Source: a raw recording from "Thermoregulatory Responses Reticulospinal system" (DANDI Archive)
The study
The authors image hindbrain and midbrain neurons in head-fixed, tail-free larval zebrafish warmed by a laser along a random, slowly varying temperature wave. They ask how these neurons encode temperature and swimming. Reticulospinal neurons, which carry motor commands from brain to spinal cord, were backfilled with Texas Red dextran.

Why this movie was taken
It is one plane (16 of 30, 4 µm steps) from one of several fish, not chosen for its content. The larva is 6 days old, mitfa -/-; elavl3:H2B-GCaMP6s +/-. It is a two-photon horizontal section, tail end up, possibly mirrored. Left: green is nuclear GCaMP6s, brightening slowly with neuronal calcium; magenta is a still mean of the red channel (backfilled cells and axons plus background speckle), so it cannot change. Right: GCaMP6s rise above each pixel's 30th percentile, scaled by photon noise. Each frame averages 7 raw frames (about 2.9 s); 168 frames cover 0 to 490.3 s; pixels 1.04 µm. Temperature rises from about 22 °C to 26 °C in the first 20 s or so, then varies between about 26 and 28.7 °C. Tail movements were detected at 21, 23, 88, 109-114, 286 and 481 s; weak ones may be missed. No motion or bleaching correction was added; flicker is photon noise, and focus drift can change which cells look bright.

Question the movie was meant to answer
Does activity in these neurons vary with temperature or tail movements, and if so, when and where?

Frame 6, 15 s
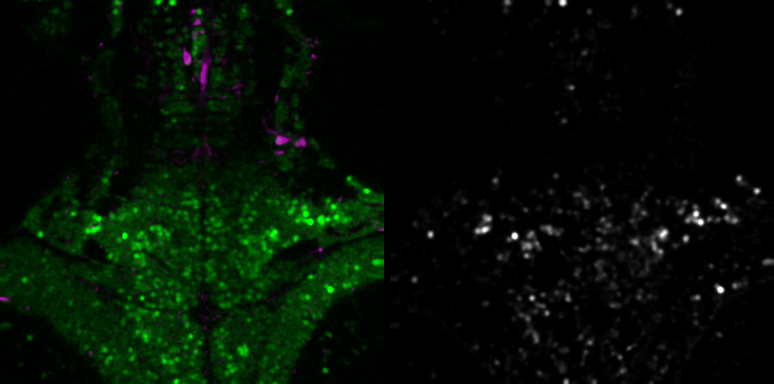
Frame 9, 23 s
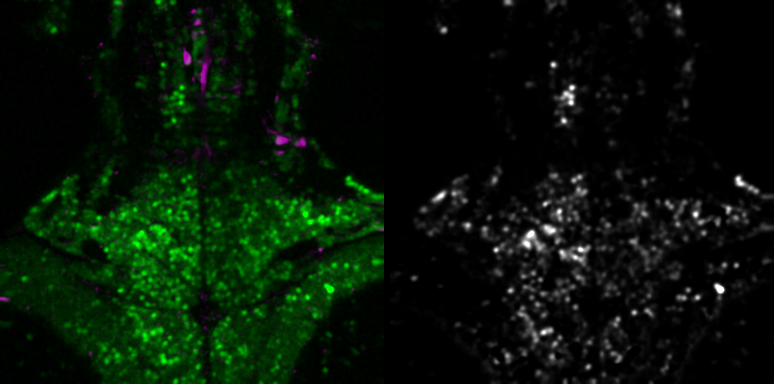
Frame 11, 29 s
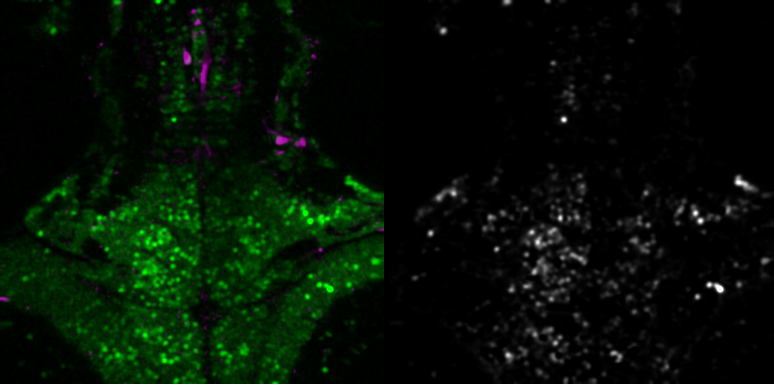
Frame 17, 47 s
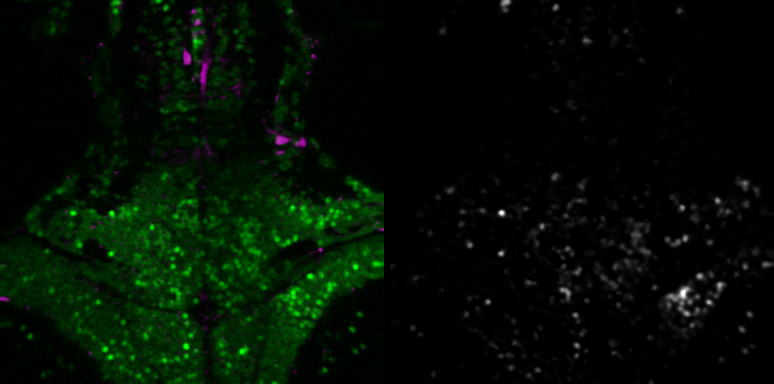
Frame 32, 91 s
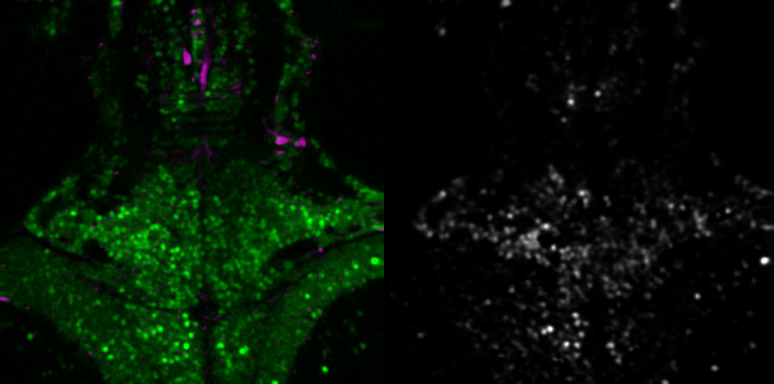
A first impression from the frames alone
Warming-rate and cooling-rate neurons lie intermingled, and neighbours can peak in sequence around a temperature trough. A close pair in the favoured wing brightens at 12-15, 56, 167, 194, 376 and 476 s, during warming or rewarming. Other wing nuclei on both sides appear at about 250 and 364-367 s during cooling, in matching positions. The earlier trace analysis supported rate signals of both signs and no clear coding of absolute temperature. A further detail is that a nucleus close beside the pair is already bright at 367 s, before the trough near 370 s, and the pair joins it by 376 s. Neighbours may therefore signal different phases of the wave, such as slowing of cooling versus actual warming. Such a local comparison of opposite rates could tell the fish whether conditions are improving. The sequence rests on one trough and on nuclear calcium that lags firing by seconds.

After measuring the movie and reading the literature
Warming and cooling neurons share fish hindbrain wings
In one larval zebrafish, 5 of 78 nuclei in the side lobes of the hindbrain reliably brighten as the water warms and 8 as it cools, much as this laboratory has already published, but like sits next to like, and the claim that neighbours fire in a fixed order around cold points rests on one event out of nine.

The finding makes three claims: hindbrain wing neurons signal warming and cooling rates, the two kinds are intermingled, and neighbours peak in sequence around a temperature trough. The last fails, the second is mostly wrong at the scale of neighbours, and the first holds in this fish.

Sequence. A separate nucleus 5.5 pixels from the third warming nucleus lights up 6.9 s before the pair at the 369 s trough. That is 1 of 9 scored troughs. At six the lead is 0.2-1.5 s, less than a frame; at two it is silent; once it fires alone. On the opening ramp it leads by 2.7 s. Its activity has no acceleration component and leans towards cold level. A single early onset explains this better than a phase code.

Arrangement. Both signs share the wings, with opposite types about 20-40 µm apart, but nearest rate-locked neighbours there share sign in 0.92 against 0.48 expected (p 0.009). After background removal this is 0.73 (p 0.148) or 0.93 (p 0.006). Nothing shows mixing beyond chance.

Rate signals. In the left wing a pair of nuclei, and a third above them, brighten several-fold over a flat surround. Of 78 nuclei in both wings, 5 keep a warming and 8 a cooling preference in both halves of the movie, above 70 shifted or foreign temperature records; the counts become 5 and 9 after six background components are removed. One pair member and the third nucleus correlate at 0.36-0.38. The left pair member is poorer: it fails held-out prediction (p 0.315) and also peaks near 184 s in cooling and near 407 s as warming ends. Level-dominated nuclei exist too (29 of 92).

Other fish. All five others contain both signs before control. With three background components removed both signs survive in 3 of 5, with six in none. Those components hold neural light as well, so this is a harsh test, but in fish 03 the background itself follows rate (r -0.75), the two signs mirror each other at -0.95 and tissue outlines move together. Focus motion locked to heating rate could therefore imitate opposite-signed neighbours. The authors stabilised scanning against heat expansion; imperfect correction is my inference. No signed focus measure can be made from these single planes.

Seen: rate-locked fluorescence of both signs in one fish's wings. Untested: spiking, cell type, wiring, and whether the fish compares the signals. The source paper, PMC10310322, which I opened, already reports neurons tuned to rising, falling and accelerating temperature, the last mostly in hindbrain. What remains is a local example and a caution about rate-locked focus motion.

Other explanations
1. Focus motion following dT/dt, for example lagging 'Stable Z' correction of heat expansion (mechanism inferred; record and Methods state stabilisation). It could make neighbours at different depths change in opposite phase. For: in fish 03 background PC r = -0.75 with rate, plus and minus pools mirror at r -0.95, tissue outlines co-vary, and no excess remains after background removal; fish 05 background r 0.62 and loses its excess at 6 components. Background components also contain neural light, so loss is not proof. In the main movie plus and minus pools also mirror at -0.76 and a faint tissue-edge pattern is visible. Against there: largest background r -0.26, wing counts unchanged, right pair member rises to 0.52. About 10% for the main wing nuclei; about 65% for much of fish 03.
2. Swim-related activity. Few swims, regressed out; rises occur without detected swims, though weak swims may be missed. About 5%.
3. Spontaneous bursts matched by eye to warming. Plausible for part of the left member and the (94.5,217) nucleus; rejected for the counted nuclei by null temperatures.
4. Early nucleus signals slowing of cooling. Acceleration r -0.04; lead does not repeat. About 3%. It does pass a held-out joint fit (R 0.30, p 0.015), driven by negative level (-0.35), so a cold-level preference is a better reading.
5. One cell shifting rather than two nuclei. Both are bright at 374-377 s; demixed correlation -0.03.

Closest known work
PMC10310322 (opened): same laboratory, dataset and stimulus; already identifies warming, cooling, acceleration and level receptive fields, including hindbrain ones. Left as new: only a local description, that both signs occur in one plane's lateral wings, grouped by sign, in 1 fish. It cites Haesemeyer et al. 2018 for neurons computing rate of temperature change; a guessed id, PMC6078735, was not in the open collection, so that is second-hand. PMC9701816 and PMC10641456 (not opened, abstracts seen): thermosensory work in fly larvae; another animal and level.

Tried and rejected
Level, rate and acceleration fits held out by halves against shifted and other-fish temperatures. The nearest-segment lookup in a check merged 'early' with 'upper'; replaced by hand-placed and demixed regions. Half-rise windows in a check were coarse and sometimes caught an earlier peak; a check replaces them. Not run: left-right symmetry, signed z-motion (no stack), matched planes in other fish, steps or sinusoids.
Could processing have produced it? 7-frame averaging and 6 s mean temperatures cannot create rate locking but make leads under about 3-6 s unreadable; the 6.9 s lead is only just beyond that. Smoothing and 5.5 px spacing mix the two neighbours, hence the demixing. Display clipping is slight: 9, 0, 6, 4 and 11 of 168 frames at the left, right, third, early and (73,214) nuclei. The right panel's rise above each pixel's 30th percentile was not used for measurement. Selecting listed frames did exaggerate the left member's tuning.

